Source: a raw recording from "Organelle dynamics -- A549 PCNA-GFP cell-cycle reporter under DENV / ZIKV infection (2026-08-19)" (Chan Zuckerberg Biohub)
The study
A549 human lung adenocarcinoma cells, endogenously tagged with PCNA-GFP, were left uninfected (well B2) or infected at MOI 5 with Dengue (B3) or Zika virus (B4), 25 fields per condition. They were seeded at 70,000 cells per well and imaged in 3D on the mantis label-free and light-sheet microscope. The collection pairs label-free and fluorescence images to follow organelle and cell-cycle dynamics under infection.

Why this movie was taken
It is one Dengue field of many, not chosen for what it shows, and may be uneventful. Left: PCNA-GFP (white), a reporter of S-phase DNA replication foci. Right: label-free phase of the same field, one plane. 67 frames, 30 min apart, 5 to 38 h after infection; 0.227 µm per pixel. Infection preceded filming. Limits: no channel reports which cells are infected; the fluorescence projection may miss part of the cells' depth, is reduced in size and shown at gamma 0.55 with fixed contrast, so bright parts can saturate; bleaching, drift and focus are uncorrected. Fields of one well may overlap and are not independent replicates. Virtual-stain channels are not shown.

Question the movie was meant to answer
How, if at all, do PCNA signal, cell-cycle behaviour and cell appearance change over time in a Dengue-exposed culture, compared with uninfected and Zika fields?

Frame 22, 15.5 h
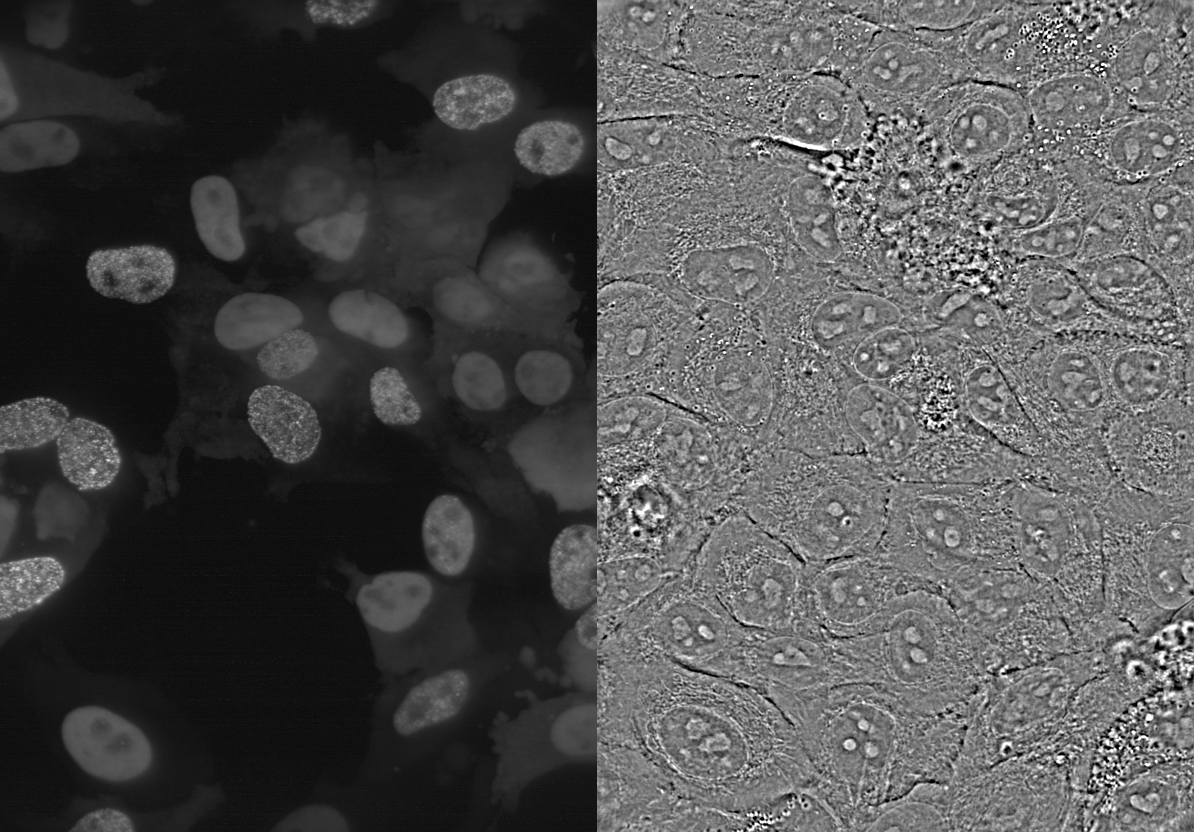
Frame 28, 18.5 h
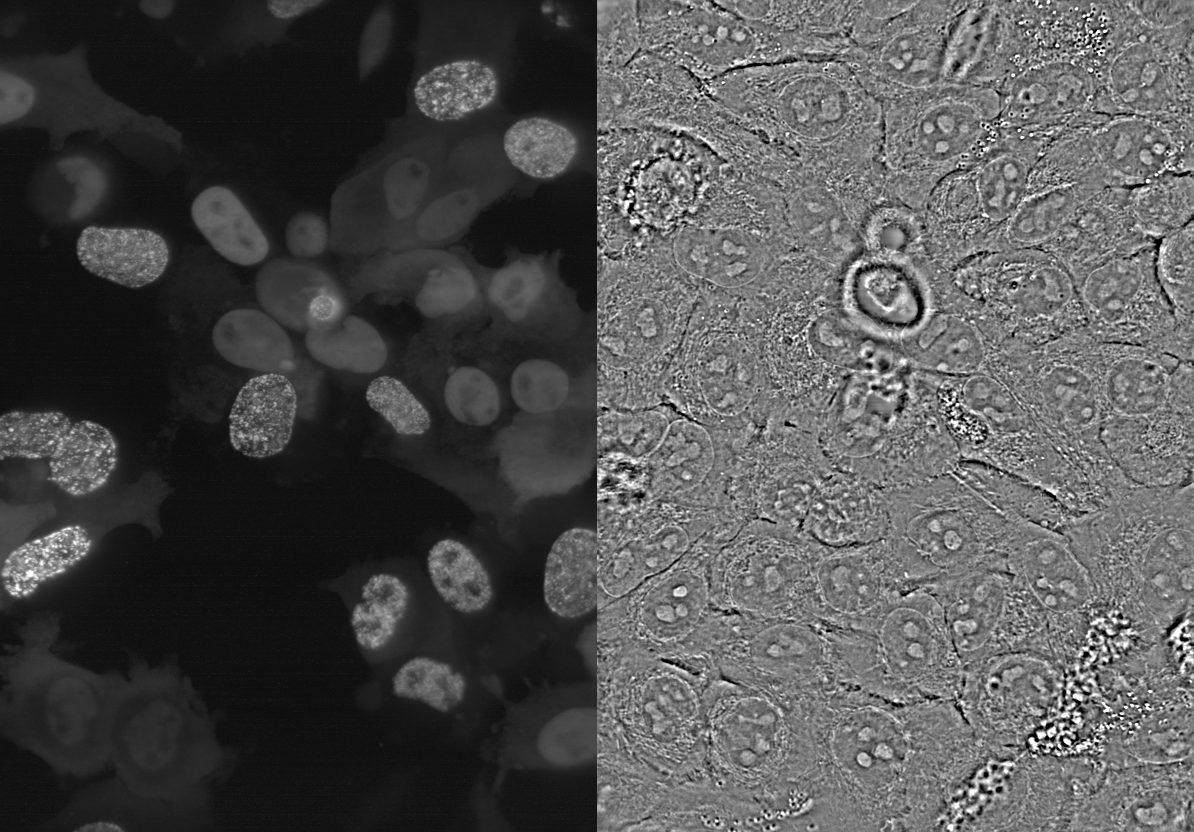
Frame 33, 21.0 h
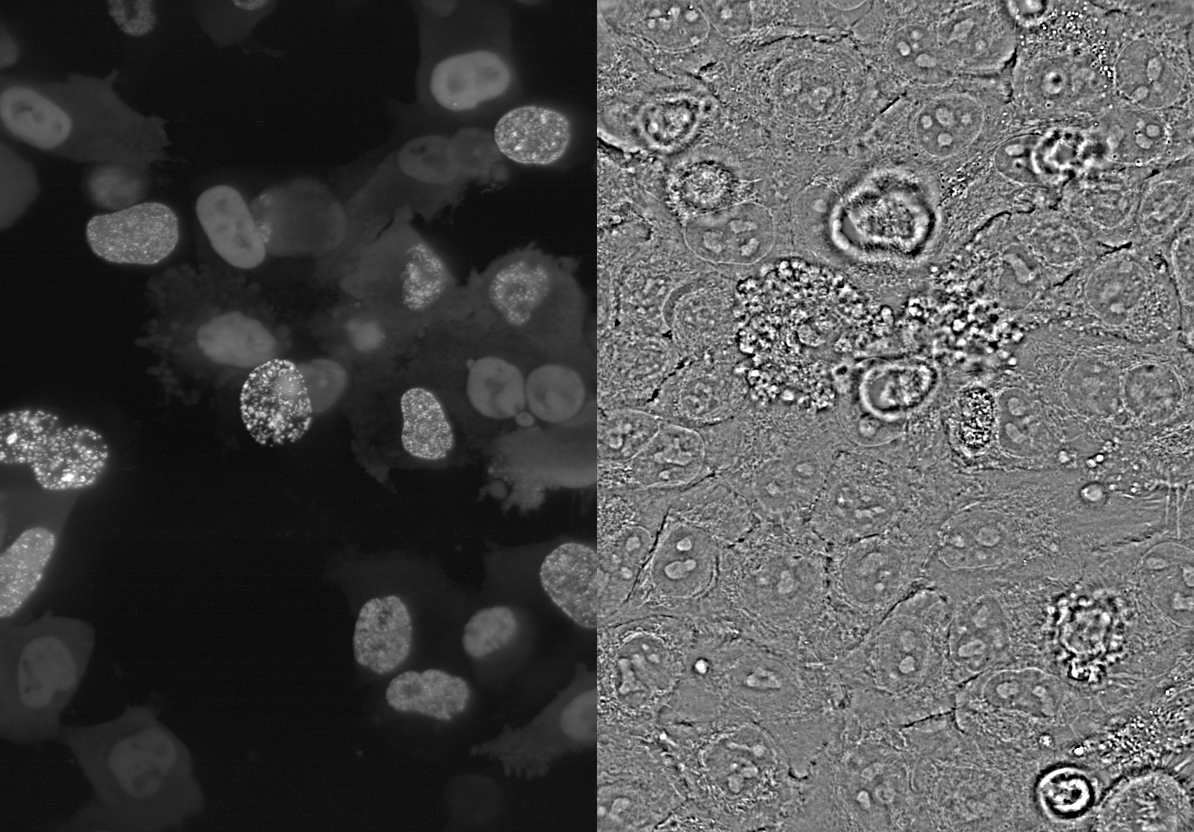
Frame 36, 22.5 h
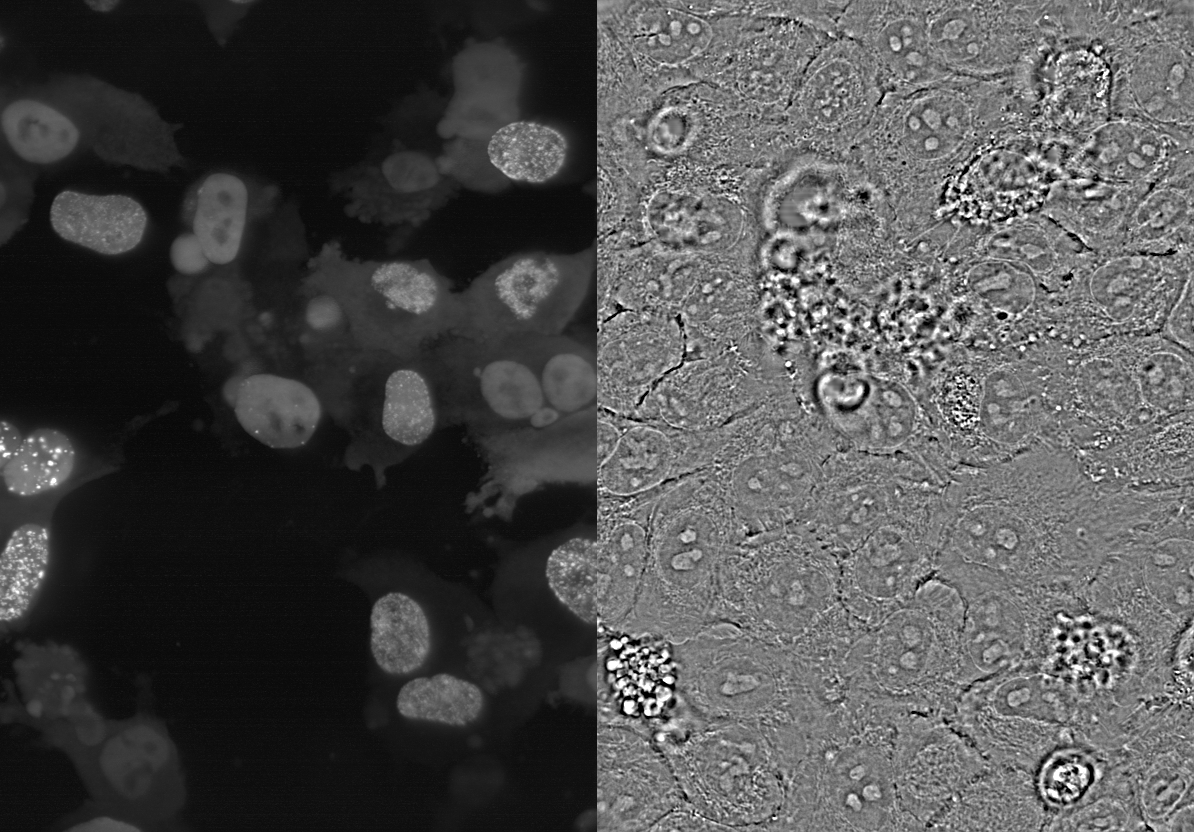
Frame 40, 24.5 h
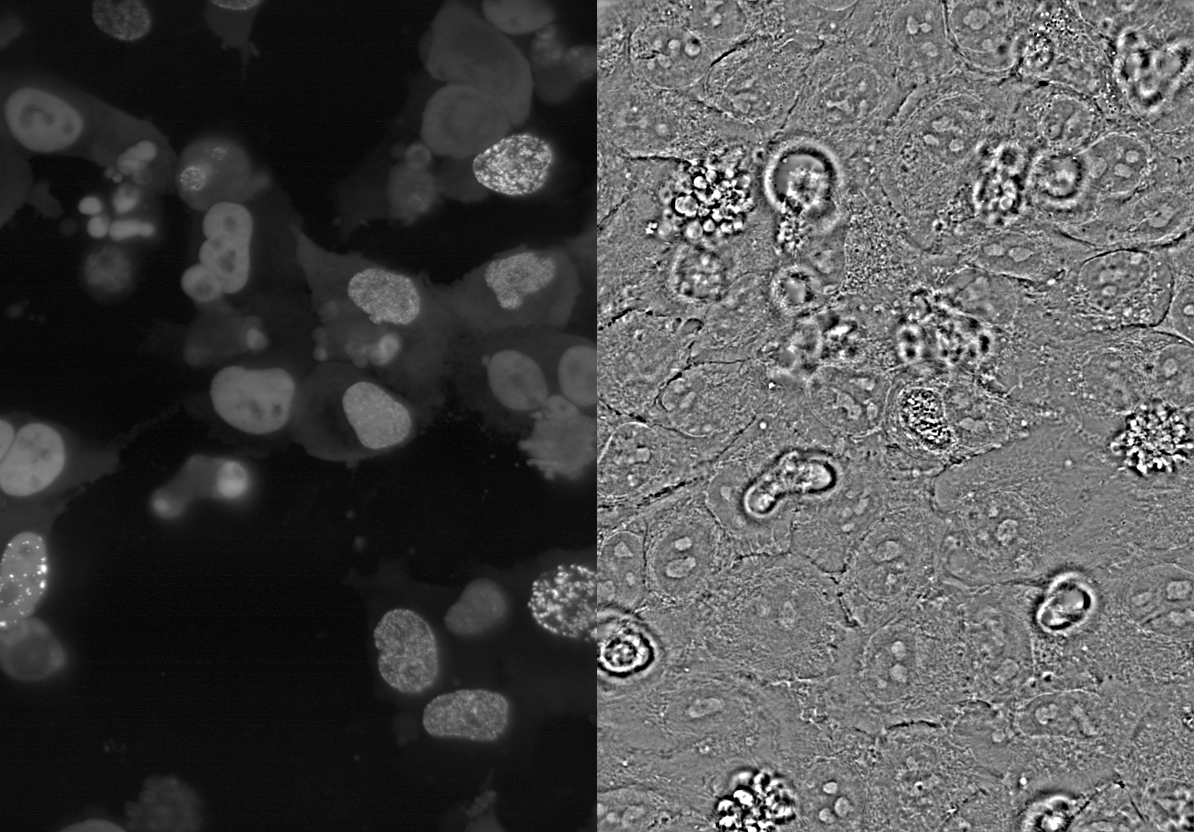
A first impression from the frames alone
Death falls mainly on PCNA-GFP-positive cells while interleaved untagged cells stay flat and divide. From 15.5 h most identifiable corpses contain PCNA signal, and only about four tagged nuclei are clearly intact by 38 h. Untagged cells in the same layer stay spread and several divide or enter mitosis between 25.5 and 35.0 h. The two populations share medium, virus dose and light, which makes a natural within-field comparison. The tagged cells could be a clone with higher virus uptake or weaker antiviral defence, or the edited PCNA could make virus-induced stress lethal. The tag alone seems insufficient, because tagged cells are reported to survive in the uninfected fields. Detection bias remains, because a corpse with signal is easier to recognise.

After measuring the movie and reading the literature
Tagged cells vanish; untagged neighbours persist under Dengue
In one Dengue-exposed field, intact green-tagged nuclei fell from 25 to 4 in 33 hours while untagged ones beside them went from 17 to 25, but only one of two other Dengue fields showed the same gap and the cause cannot be read from the movie.

What could not be tested comes first. No channel shows infection, the tagged and untagged cells were not sorted, there is one well per condition, and a cell-by-cell fate test mostly failed: 26 of 39 phase-only tracks were lost. The cause of the difference is therefore untested.

What is seen is a patchwork of A549 cells, some with PCNA-GFP and some without. In the main field flat tagged nuclei go from 25 to 17, 6 and 4 at frames 1, 34, 50 and 67, while untagged ones go from 17 to 22, 20 and 25. Tagged cells round, bleb and fragment; 21 of 22 corpses at frame 50 contained GFP, but only 15 of 22 at frame 67. In the 13 blind-scored tracks, all 6 replaced by corpses were tagged, and 5 of 7 called intact were untagged, one of the other two being a tracking jump. Untagged cells are not spared entirely: some fill with vacuoles late, and some corpses have little GFP.

The raw-data handling is unlikely to have made the result. The projection may miss raised cells and lower corpse GFP, and display scaling affects brightness, but survivors were found in single-plane phase and GFP was two-peaked with a wide gap. The single plane can hide nuclei under corpses, and migration across the field edge enters the counts, so these are net numbers and not death rates.

Other movies both support and limit the claim. Dengue 0014 shows the gap, Dengue 0085 does not (p=0.59), and the one Zika field shows it moderately. In uninfected 0006 tagged nuclei rise from 10 to 16, yet untagged ones rise more, from 3 to 10. The Dengue-specific part of the difference is thus unproven (ratio 0.51, 0.10-2.7). Pooled tagged loss in Dengue differs from that control field (p=0.002-0.004), Zika does not (p=0.13).

The most economical reading is an ordinary subline difference in susceptibility, with faster growth or migration of untagged cells contributing. The nearest opened paper shows lasting differences in adenovirus susceptibility among A549 subpopulations; A549 clones lacking RIG-I die from Zika infection that wild type tolerates. Sensitisation by the edited PCNA or by light is possible but not favoured.

The record mentions no GFP-negative fraction and has no paper. The practical message is modest: in 2 of 3 Dengue fields examined, late PCNA readouts come from a shrinking subset that is lost faster than its untagged neighbours. Sorting both fractions, infecting separately and staining for viral protein would decide the cause.

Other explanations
1) Untagged cells grow or migrate faster in any well: contributes, about 20% as main cause. For: the untagged share rises in uninfected 0006 too. Against: does not explain absolute tagged loss or GFP-filled corpses. 2) Edited PCNA, or light absorbed by GFP, makes infected cells fragile: about 15%. For: only tagged cells carry it. Against: tagged nuclei persist in uninfected fields. Not separable without sorting. 3) Local patchiness of infection or position: about 10%. For: classes sit in patches and 0085 differs. Against: seen again in 0014. 4) Detection bias for glowing corpses: under 5%, since the result rests on survivors picked in phase. 5) Tag fading or silencing: under 5%. Few intermediates (0 of 39 at frame 34, 1 of 27 at 50, 1 of 29 at 67) and three of four survivors at 89-100 grey levels.

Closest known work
Nearest: PMC11542551 (opened at passages). A549 clonal isolates and subpopulations keep high or low adenovirus susceptibility for at least 9 weeks. Same: A549, stable subline differences. Different: adenovirus, viral gene expression, no tag, no mixed-field death. PMC7349056 (opened at passages): RIG-I-deficient A549 clones die by apoptosis with Zika, wild type does not. Same: A549, flavivirus. Different: deliberate knockout, separate cultures, low dose, days. PMC9147676 (opened at passages): mutant parainfluenza virus selects one of two prostate lines in mixed culture. Different: virus, cells, two known lines. Left as new: only that an uneven loss by tag status is visible in this PCNA-GFP dataset.

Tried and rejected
GFP overlap with rough phase texture: 55-82% of rough area in Dengue, but similar in uninfected 0006 when tagged cells round, so not specific. GFP-bright area as survival: misleading in 0085, where merged GFP-filled cells keep area constant while nuclei fall. Automatic tagged count: undercounts nuclei in GFP-filled cytoplasm (Zika 5 against 15 by eye). Phase-only tracking: 26 of 39 tracks lost and one identity jump. A further Dengue movie could not be opened.

